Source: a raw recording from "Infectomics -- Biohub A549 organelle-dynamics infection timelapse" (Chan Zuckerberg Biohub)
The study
Live A549 human lung adenocarcinoma cells carrying fluorescent organelle reporters are imaged in 3D over time on Mantis, a label-free and light-sheet microscope, with or without flavivirus. With this marker, six uninfected fields (well B1) and six Zika fields (well B2) were filmed.

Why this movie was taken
It is one of many in a collection recording organelles during infection, not chosen for what it shows; it may be uneventful. Cells received Zika virus at MOI 5. Top: fluorescence, green = TOMM20 (mitochondria), magenta = mCherry viral infection sensor. From general knowledge, not the record, such sensors are anchored in the endoplasmic reticulum and move into the nucleus once cut by the viral protease. Bottom: label-free phase of the same field, one plane. 66 frames, 30 min apart, 3.5 to 36 h after infection (taking the archive's time as the first frame); 0.186 µm per pixel. Fluorescence is a projection that may miss part of the cells' depth, with gamma 0.7 and fixed contrast; the brightest parts can saturate. Bleaching, drift and focus are uncorrected. Fields of one well may overlap.

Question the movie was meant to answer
Do mitochondria, the sensor signal and cell shape change over time in Zika-exposed cells, and if so when and in which cells?

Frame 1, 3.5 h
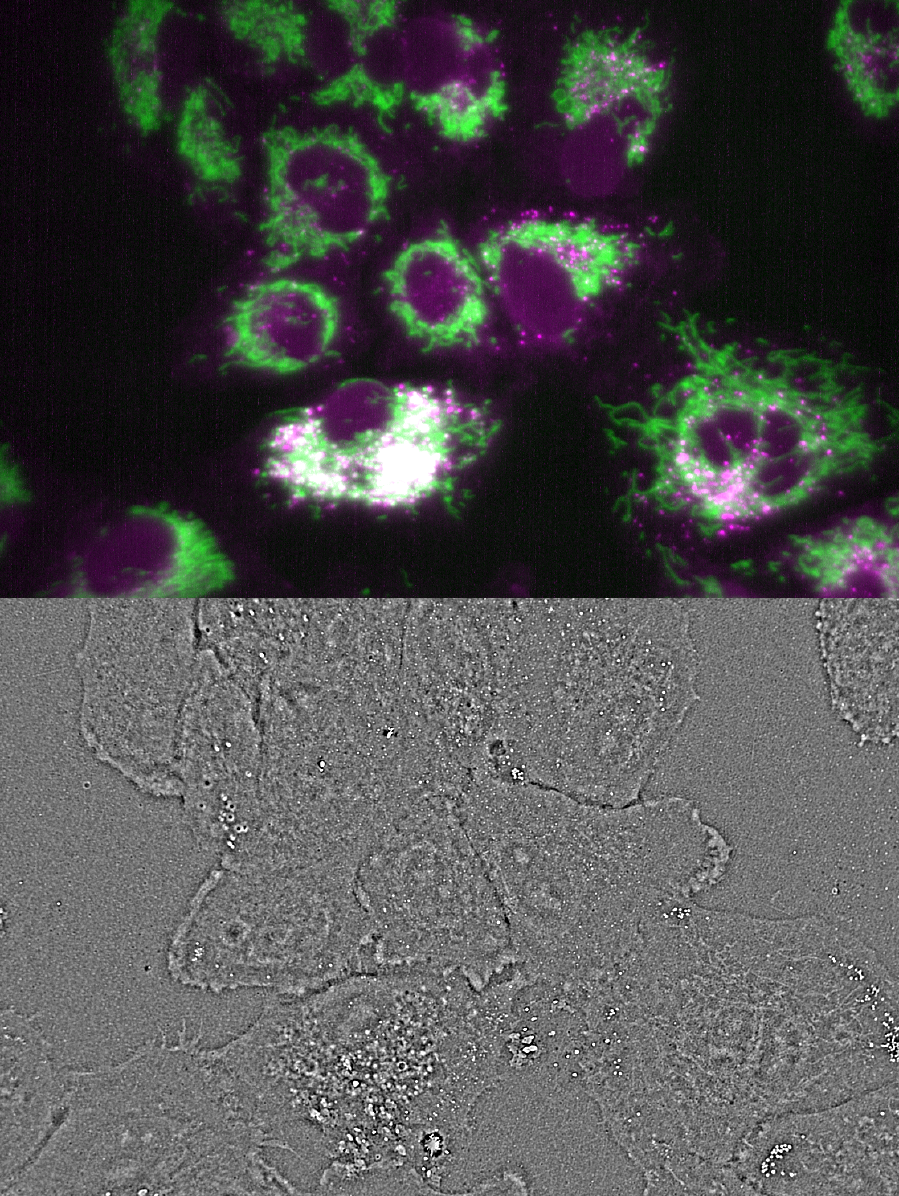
These A549 lung epithelial cells carry two reporters that ask how Zika takes over a cell. TOMM20, part of the import gate in the mitochondrial outer membrane, outlines a network that constantly fuses, divides and moves along microtubules. The viral sensor should sit on the endoplasmic reticulum, where flaviviruses build their replication sites, until the viral protease cuts it and mCherry enters the nucleus.

At 3.5 h the cells look healthy: they are spread flat, with ruffled free edges and close contacts with neighbours. Their mitochondria crowd around or beside the nucleus, and in the large cell with a divided or double nucleus they extend outward as long tubules. Most nuclei already hold dim, even mCherry. Little viral protease is expected this early, so this is probably baseline leakage, and infection would have to show as a rise above it. The mCherry puncta are probably lysosomes, where this acid-resistant protein can persist.

One cell stands apart: its cytoplasm is packed with refractile granules and saturates in both channels while its nucleus stays dim. It may be stressed or full of autofluorescent lysosomes, so its brightness is not evidence of infection.

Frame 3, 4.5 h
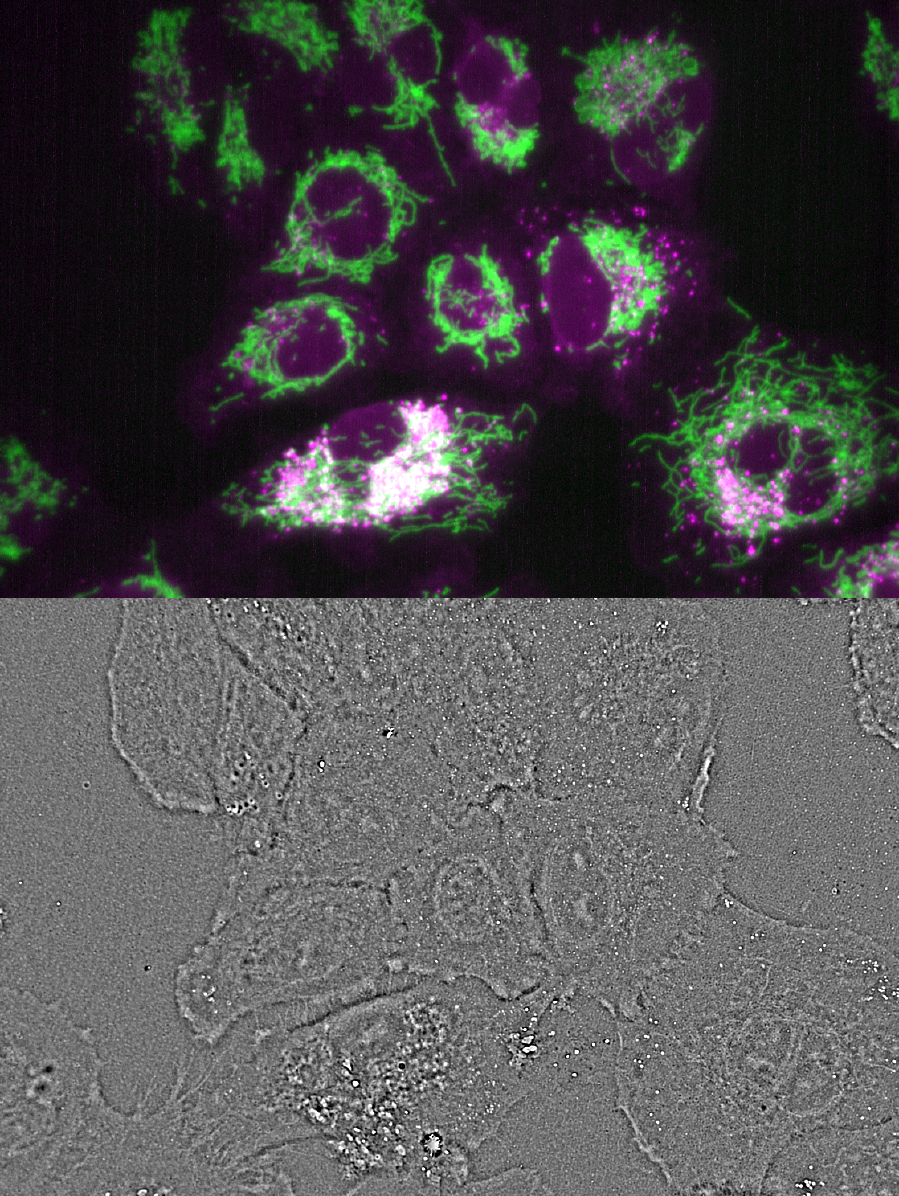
The cells are still remodelling like healthy, motile epithelium, and no nucleus gains mCherry clearly above its 3.5 h level, so the sensor gives no sign of viral protease yet. This does not exclude entry or early translation, which can precede detectable cleavage.

Mitochondria now read as separate tubules in most cells. Sharper focus probably explains part of that, so I would not call it increased fusion. In the granule-packed cell, however, TOMM20 tubules reach progressively farther into the cytoplasm as the cell lengthens, probably carried along microtubules. Its granules now resolve partly into mCherry puncta among those tubules, which fits a lysosome-rich but living cell and weakens the idea that it is failing.

At the free edge, the cell with the side-placed nucleus loses its broad ruffle, as lamellipodia do when protrusion stalls. The large cell now shows two nuclear outlines in phase, with mitochondria threading between them, favouring two nuclei over one lobed nucleus.

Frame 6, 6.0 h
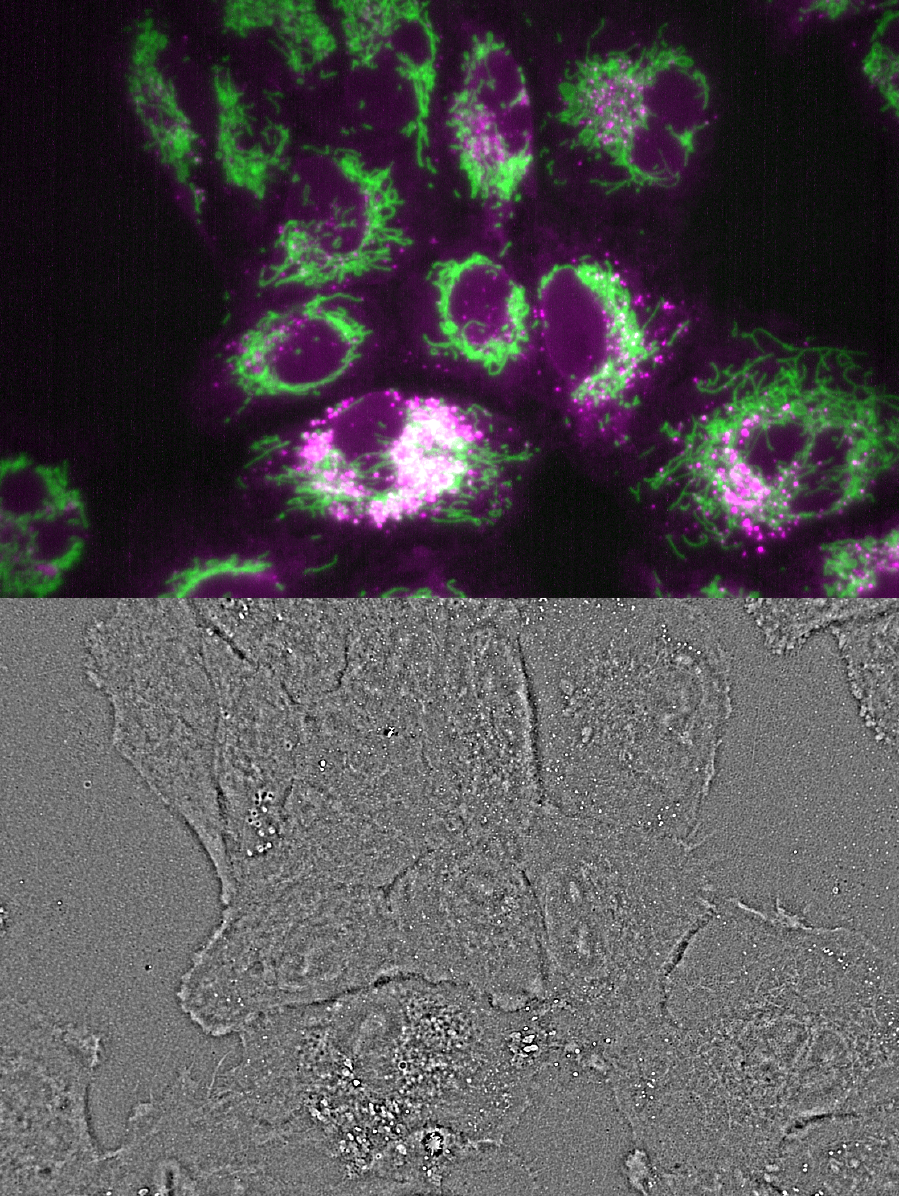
The cells are rearranging their cytoplasm as they crawl and pull on one another, still without a sign of viral protease. Nuclear mCherry stays near its earlier level, even in the side-placed nucleus, which was already the brightest.

The granule-packed cell draws its mitochondria in by 5.0 h and stays compact, with mCherry puncta gathered close around the nucleus. The outward reach I described at 4.5 h was therefore transient, probably microtubule transport shifting back and forth as the cell changed shape. The cell with the side-placed nucleus narrows its mitochondrial cap into a crescent along the nucleus, while a neighbour's mitochondrial ring opens on one side. Because the directions differ and tubules persist, migration and polarity explain this better than fragmentation or viral collapse of the network.

At the upper free edge, one cell's broad rim becomes a tapered border reaching toward the cell below, and its mitochondria align with it, suggesting tension along the long axis.

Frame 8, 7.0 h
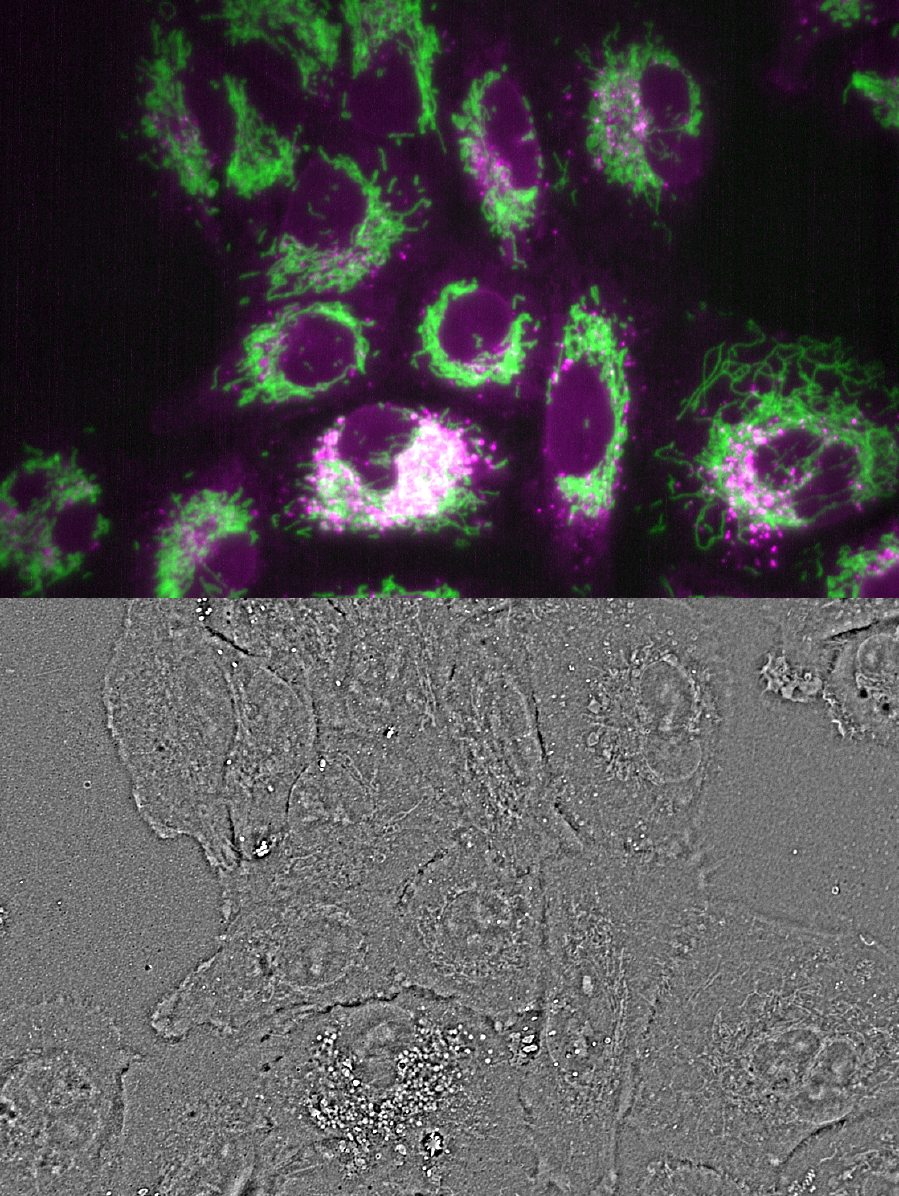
The cell with the side-placed nucleus is crawling into the gap between the granule-packed cell and the large binucleate cell. By 6.5 h it has lengthened and its mitochondria trail along one flank; by 7.0 h its nucleus has advanced most of its own length, with mitochondria at both ends and mCherry puncta extending into the leading end. In phase, its body now fills ground that was bare at 6.0 h and its long side lies against the large cell. Neighbours move much less, so this is migration rather than drift. Actin-driven protrusion probably leads, with myosin and microtubule motors bringing nucleus and organelles along. The crescent noted at 6.0 h was probably an early stage of this repolarisation.

The large cell's outer mitochondria remain long, looping tubules, which argues against widespread fragmentation. The migrating cell's nucleus is still the brightest, but no nucleus shows a convincing mCherry rise. The round neighbour's nucleus looks slightly clearer, perhaps because fewer mitochondria cover it. Viral protease activity therefore remains undetected.

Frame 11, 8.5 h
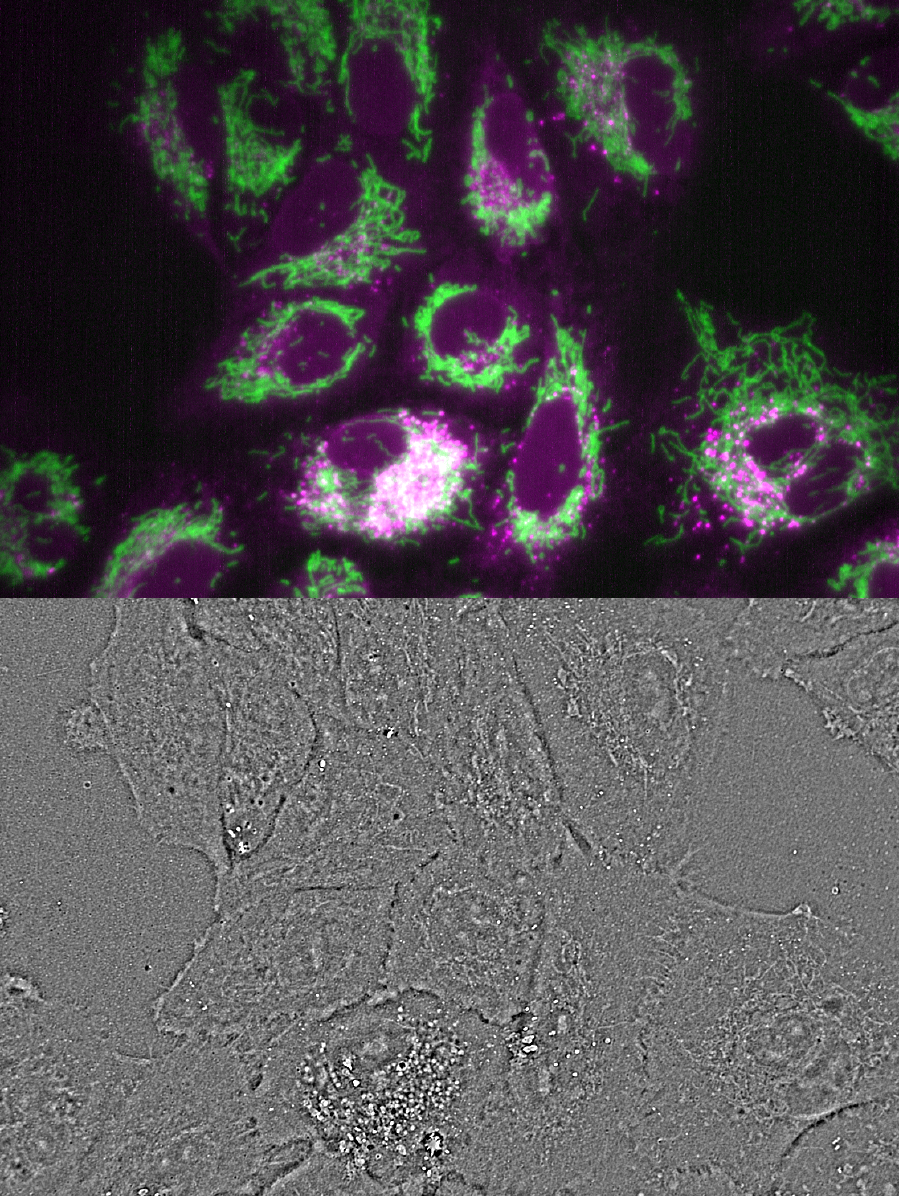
The monolayer keeps repolarising cell by cell, with no visible viral effect. The migrating cell's nucleus advances about 9 µm toward the granule-packed neighbour while the round cell beside it holds nearly still, so migration continues. Its mitochondria form a tapered trail at one end and a cap at the other.

In several neighbours the mitochondria shift to one side. The cell above the round one gathers its perinuclear arc into a slanted band by 8.0 h, and the elongated cell near the top packs its mitochondria and mCherry puncta at its lower pole. The binucleate cell sends tubules into the corner where its edge meets a neighbour, beside a concave border that suggests actomyosin tension. Microtubule motors following each cell's polarity probably explain this. Zika is reported to fragment mitochondria in neural cells (PMC7785723), but these tubules remain long and unfragmented.

No nucleus gains mCherry convincingly, and the migrating cell's was bright from the start, so viral protease activity is still undetected at 8.5 h.

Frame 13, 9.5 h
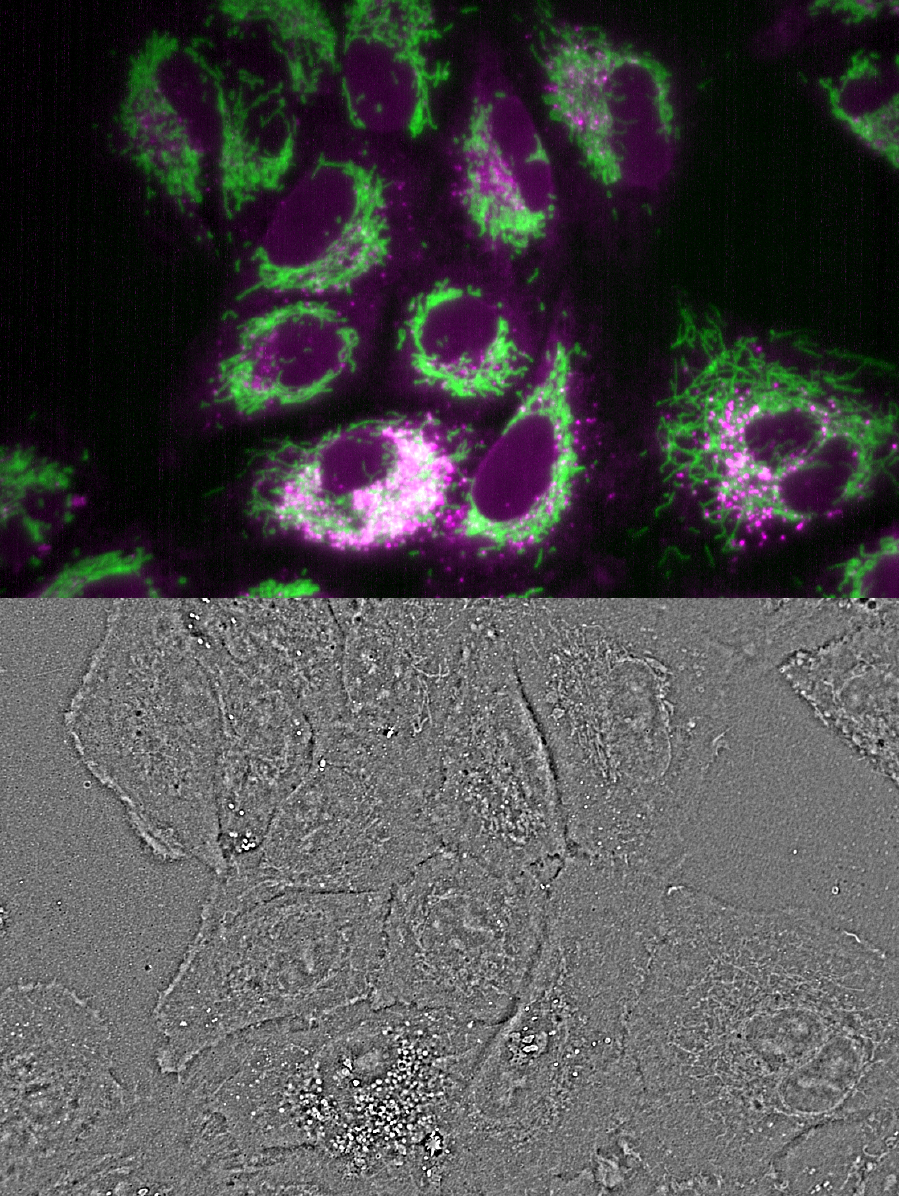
The cells around the granule-packed cell keep repositioning, and their mitochondria follow each cell's changing polarity. The migrating cell's nucleus advances about 6 µm until it lies against the border with the granule-packed cell. Its mitochondria now trail along the opposite flank and one end, leaving the nucleus's forward face nearly bare. That cell in turn sends thin TOMM20 tubules toward its far side from 9.0 h, where phase shows a spread, ruffled lamella. Its dense granules stay behind, so tubules probably ride microtubules into the new protrusion. Beyond it, a neighbour moves away and opens a bare gap.

At the upper free edge, a local ruffle at 9.0 h gives way to a broad, smooth lamella by 9.5 h. The cell above the round one reshapes its slanted mitochondrial band into a crescent hugging the nucleus.

Several nuclei look more sharply outlined in mCherry at once because the background drops across the whole field, bare areas included; the nuclei themselves do not brighten, so this is not viral cleavage. Phase now clearly separates the large cell's two nuclei, confirming that it is binucleate.

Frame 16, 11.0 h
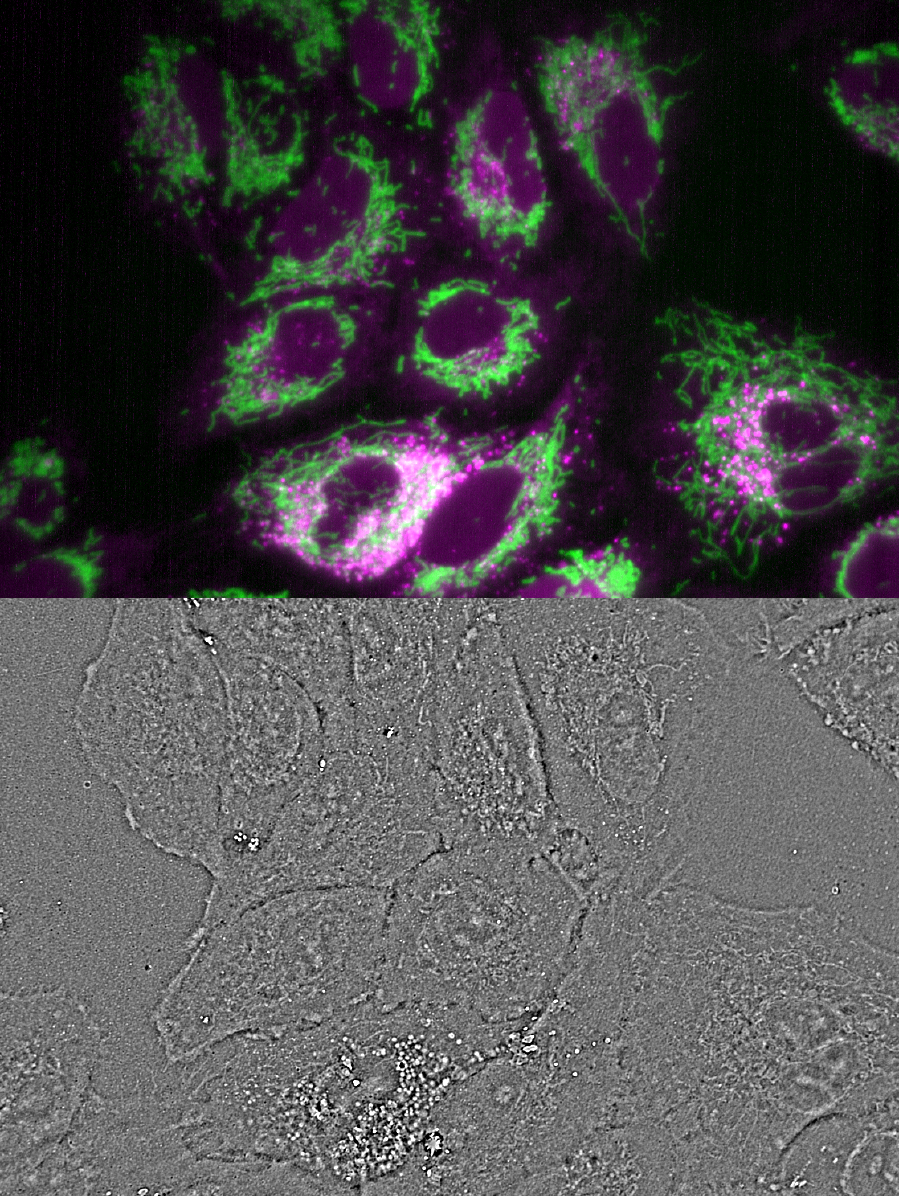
The migrating cell is pressing deeper along the granule-packed cell rather than stopping at their border. Its nucleus slides a further 12 µm or so while the round cell's nucleus barely moves. Its mitochondria stretch behind into a tapered tail, as expected when the rear lags. The round cell's border bulges outward beside that tail, probably taking up space it has left.

The granule-packed cell loosens its dense mass, and by 11.0 h long TOMM20 tubules run along its upper side. From 10.0 h a second compartment largely free of mitochondria and puncta opens beside its nucleus. This could be another nucleus or lobe uncovered as organelles move, or a vacuole; phase does not resolve which, so I would not call it a viral effect.

In the upper cell facing the bare gap, the nucleus advances and tubules extend past it into a narrow point by 11.0 h, showing repolarisation without fragmentation. No nucleus that can be followed gains mCherry convincingly, so viral protease activity remains undetected.

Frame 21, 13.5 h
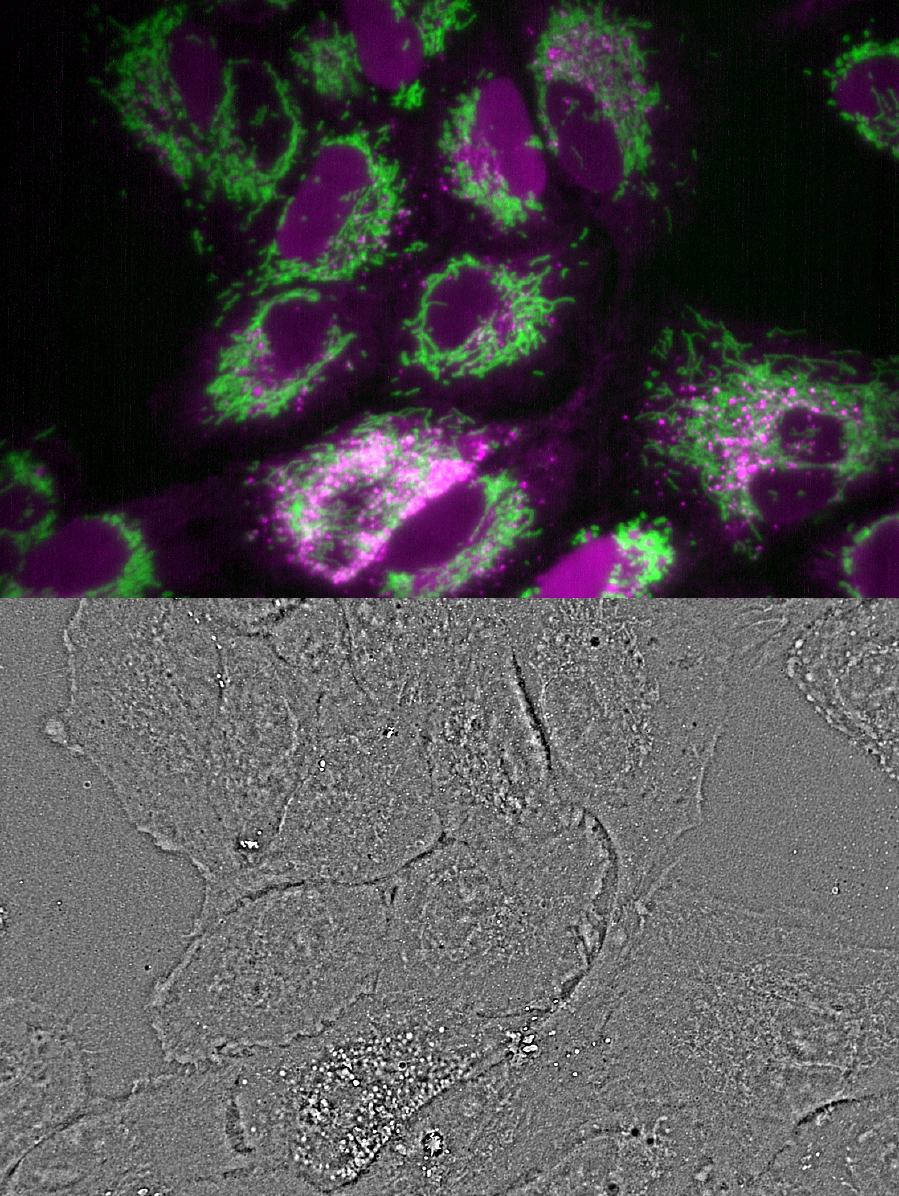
The first credible sign of viral protease activity appears in some cells. Nuclear mCherry rises in the elongated cell near the top, most clearly from 13.0 h, and more modestly but steadily from about 11.5 h in the cell with the mitochondrial crescent; a nucleus at the lower edge is also bright by 12.5 h, though it was only partly in view before. The round cell has barely changed, and its neighbour on the free-edge side and the binucleate cell stay dim, so focus or illumination alone would not easily explain the difference. Sensor cleavage at different times in different cells is likely, but the rise must persist to be convincing. Their mitochondria remain tubular, so no network collapse accompanies it.

At the top edge a cell rounds up at 12.5 h and has flattened by 13.0 h, as in mitosis, though only part of it is in view. The round cell pushes its outer border into a broad arc, and its TOMM20 tubules fan out toward that side. The upper cell's mitochondrial point retracts while its lamella spreads into the bare gap. In the granule-packed cell, organelles refill the clear compartment, favouring transient crowding changes over a stable vacuole. The migrating cell has largely slowed.

